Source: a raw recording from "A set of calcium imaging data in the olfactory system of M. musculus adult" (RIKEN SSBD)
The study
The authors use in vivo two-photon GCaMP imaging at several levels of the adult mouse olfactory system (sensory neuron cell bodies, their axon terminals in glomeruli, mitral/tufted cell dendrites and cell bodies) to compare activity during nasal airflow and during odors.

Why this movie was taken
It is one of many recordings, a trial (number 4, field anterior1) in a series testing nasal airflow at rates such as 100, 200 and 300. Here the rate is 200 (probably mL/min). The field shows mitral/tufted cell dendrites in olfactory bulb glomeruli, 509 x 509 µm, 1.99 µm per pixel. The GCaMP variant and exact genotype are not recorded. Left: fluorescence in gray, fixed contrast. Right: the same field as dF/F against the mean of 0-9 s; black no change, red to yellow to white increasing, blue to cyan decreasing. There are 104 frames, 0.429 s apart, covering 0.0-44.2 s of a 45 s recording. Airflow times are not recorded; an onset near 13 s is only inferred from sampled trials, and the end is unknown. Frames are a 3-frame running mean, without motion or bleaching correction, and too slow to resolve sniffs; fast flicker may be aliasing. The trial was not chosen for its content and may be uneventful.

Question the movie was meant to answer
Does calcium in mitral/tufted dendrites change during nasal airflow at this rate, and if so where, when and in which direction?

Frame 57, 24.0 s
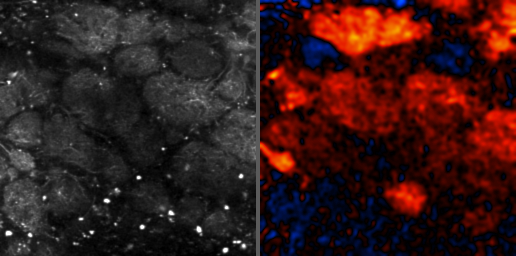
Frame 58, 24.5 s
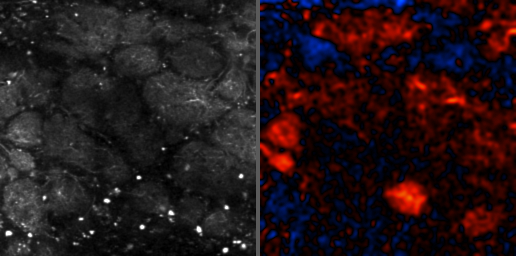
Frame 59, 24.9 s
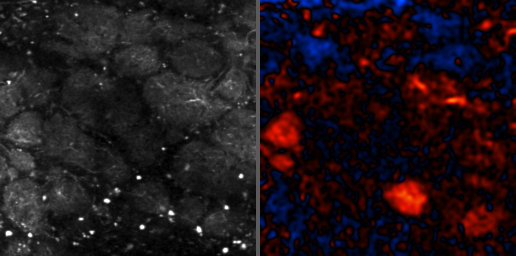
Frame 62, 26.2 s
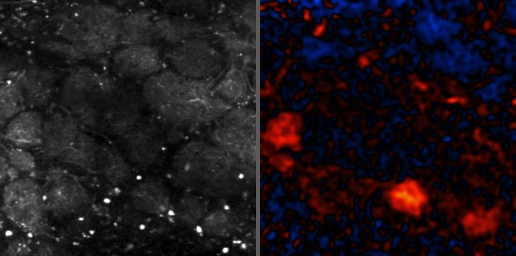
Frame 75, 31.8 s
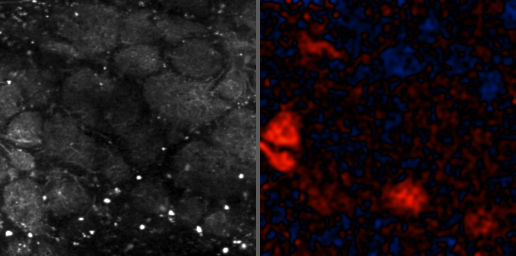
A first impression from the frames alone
A glomerulus nearly silent during the broad excitation switches on as it collapses and stays raised about 20 s. Seen: the striped tuft shows only a small onset transient, gains calcium from 24.0 s while its neighbours empty, is strongest near 28-29 s and is still raised at 44.2 s. Indicator decay cannot produce a rise, and its time course differs from that of the round tuft beside it. The summary reports the same rise in all six trials. Inference: an airflow-off response through release from lateral inhibition, delayed sensory input, or preference for the breathing pattern that returns after airflow. The background predicts a change during airflow, not one lasting longer than the response itself.

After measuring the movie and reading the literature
One glomerulus turns on when nasal airflow stops
In one mouse's smell-processing brain region, one input unit stays quiet or briefly dims while blown air excites most of its neighbours, then brightens for roughly 10 to 20 seconds as that excitation ends, in all six recordings of the same field.

The decisive tests are missing: airflow timing and breathing were not recorded, every trial seems to share one airflow duration, and there is no trial without airflow. The result concerns one glomerulus in one field, in six trials.

Blown air excites most mitral/tufted glomeruli here from about 13.3 s until about 24 s. The striped glomerulus does the reverse. In the main trial it stays at +7 to 9% during the plateau, starts a sustained rise at 24.0 s, peaks near 50% at 28.7 s, falls to half by 33 s and is still +16% at 42-45 s. The large neighbour passes its half-level at 23.6 s. Drift is below half a pixel, bright puncta do not rise, and nothing clips. Frame averaging blurs timing by about 0.4 s only.

The late rise occurs in 6 of 6 trials, at rates 100, 200 and 300, with onset at 23.2-24.5 s and +26 to +51% at 26-30 s. Its tail is clear in 3 of 6 only. Box tiling finds two other glomeruli raised then in every trial; one is just prolonged from onset.

The first reader's small onset transient is probably not this glomerulus. Active neighbours add smooth haze, so I followed the tuft's own fine texture. It falls 10-26% at onset in 6 of 6 trials, the lowest 0-1% of boxes in the field, whereas puncta contrast under similar haze falls only 2-6%. Suppression lasting through airflow is weak: beyond 2 SD in 3 of 6, absent with cross-trial templates, mixed by ring subtraction.

The best reading is an OFF response (inferred, about 85%). Its cause is untested. Release or rebound from inhibition fits onset dimming then overshoot, but the weak sustained dimming and a peak 4-5 s after offset count against a simple version (about 45%). Inhibited sensory neurons would look the same, and breathing changes can mimic OFF responses. A fixed delay from onset is disfavoured by constancy over flow rate, not excluded.

OFF responses are known. The nearest paper opened, PMC3578271, found them in 2% of 91 responding glomerular regions for odours, with duration controls in OFF cells. What remains new is nasal airflow as the stimulus and the mitral/tufted dendrite label. The probable source, Iwata et al. 2017, could not be read, so it may already show this. This is a repeatable new case of a known kind. Varying airflow duration while recording breathing and sensory terminals would settle it.

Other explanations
1. PERIPHERAL CAUSE: sensory neurons inhibited by flow and rebounding, or odour or pressure change at offset. For: same sign sequence; two-phase rise could be delayed input. Against: nothing direct; terminals not imaged. About 25%.
2. BREATHING OR SNIFFING CHANGE after airflow. For: offset sniff bursts give apparent OFF responses in awake mice (PMC3610170). Against: returning to the earlier pattern predicts baseline, not overshoot; most other glomeruli do not rise then; stereotyped timing. Breathing and brain state are not recorded. About 15%.
3. LONG DELAY FROM AIRFLOW ONSET. For: all six trials appear to share one duration, so delay and offset cannot be separated. Against: latency is 23.2-24.5 s at rates 100, 200 and 300, which disfavours flow-dependent transport; it coincides with the collapse. About 12%.
4. ARTEFACT for the late rise (motion, focus, bleaching, haze, display). Against: checks. Under 3%.
5. INDICATOR DECAY. Rejected: the signal rises from near baseline.

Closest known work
PMC3578271 (passages read): nearest. Mouse bulb two-photon imaging; 3% of responding juxtaglomerular cells and 2% of 91 responding glomerular regions had OFF responses to odour; varied duration proved offset locking in OFF cells; 4 of 7 inhibited neurons rebounded. Same: glomerular OFF response; rebound after inhibition. Differs: odour, calcium-dye signal, not mitral/tufted dendrites. Left as new: the stimulus (nasal airflow) and the mitral/tufted label; and that paper has the duration control which is missing here.
PMC4219419 (passages read): mitral cells occasionally show odour OFF responses; none in almost 1000 external-tufted pairs.
PMC3027679 (passages read): rat, odour-free airflow ON versus OFF, 12 of 45 mitral cells air-sensitive; no offset-excited cell in the passages read.
PMC6597857 (passages read): clean-air inhalation suppresses 21 of 231 superficial tufted and 2 of 89 mitral cells.
PMC3610170 (passages read): offset sniff bursts mimic OFF responses.
PMC13116878 (passages read): airflow shapes basal glomerular activity; no offset response in the passages read.
PMC11908152, PMC8059884, PMC7073388 (opened by keyword): no airflow OFF response in the passages returned.

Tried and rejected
Motion, focus, bleaching and clipping as causes of the late rise: rejected. A true small ON response: not supported; texture falls at onset in 6 of 6.
AGAINST MY READING: the cross-trial texture templates gave F0 gains near zero at onset (-0.02 to +0.02) and slightly positive at 17-23 s in 5 of 6. They depend on sub-pixel alignment between trials, so I repeated the test within trials and in an eroded ROI, and added field-box and puncta controls. The result is robust at onset and weak afterwards. Puncta contrast under haze also falls 2-6% at onset and 1-5% at 17-20 s, so the smallest sustained dimming (4%) is within that bias. With the off-response template, 20-23 s is positive in 3 of 6. Ring subtraction is mixed.
A steady flow-rate dependence: dropped. A uniform 20-s plateau: rejected; peak at 27.5-29.6 s, tail clear in 3 of 6.

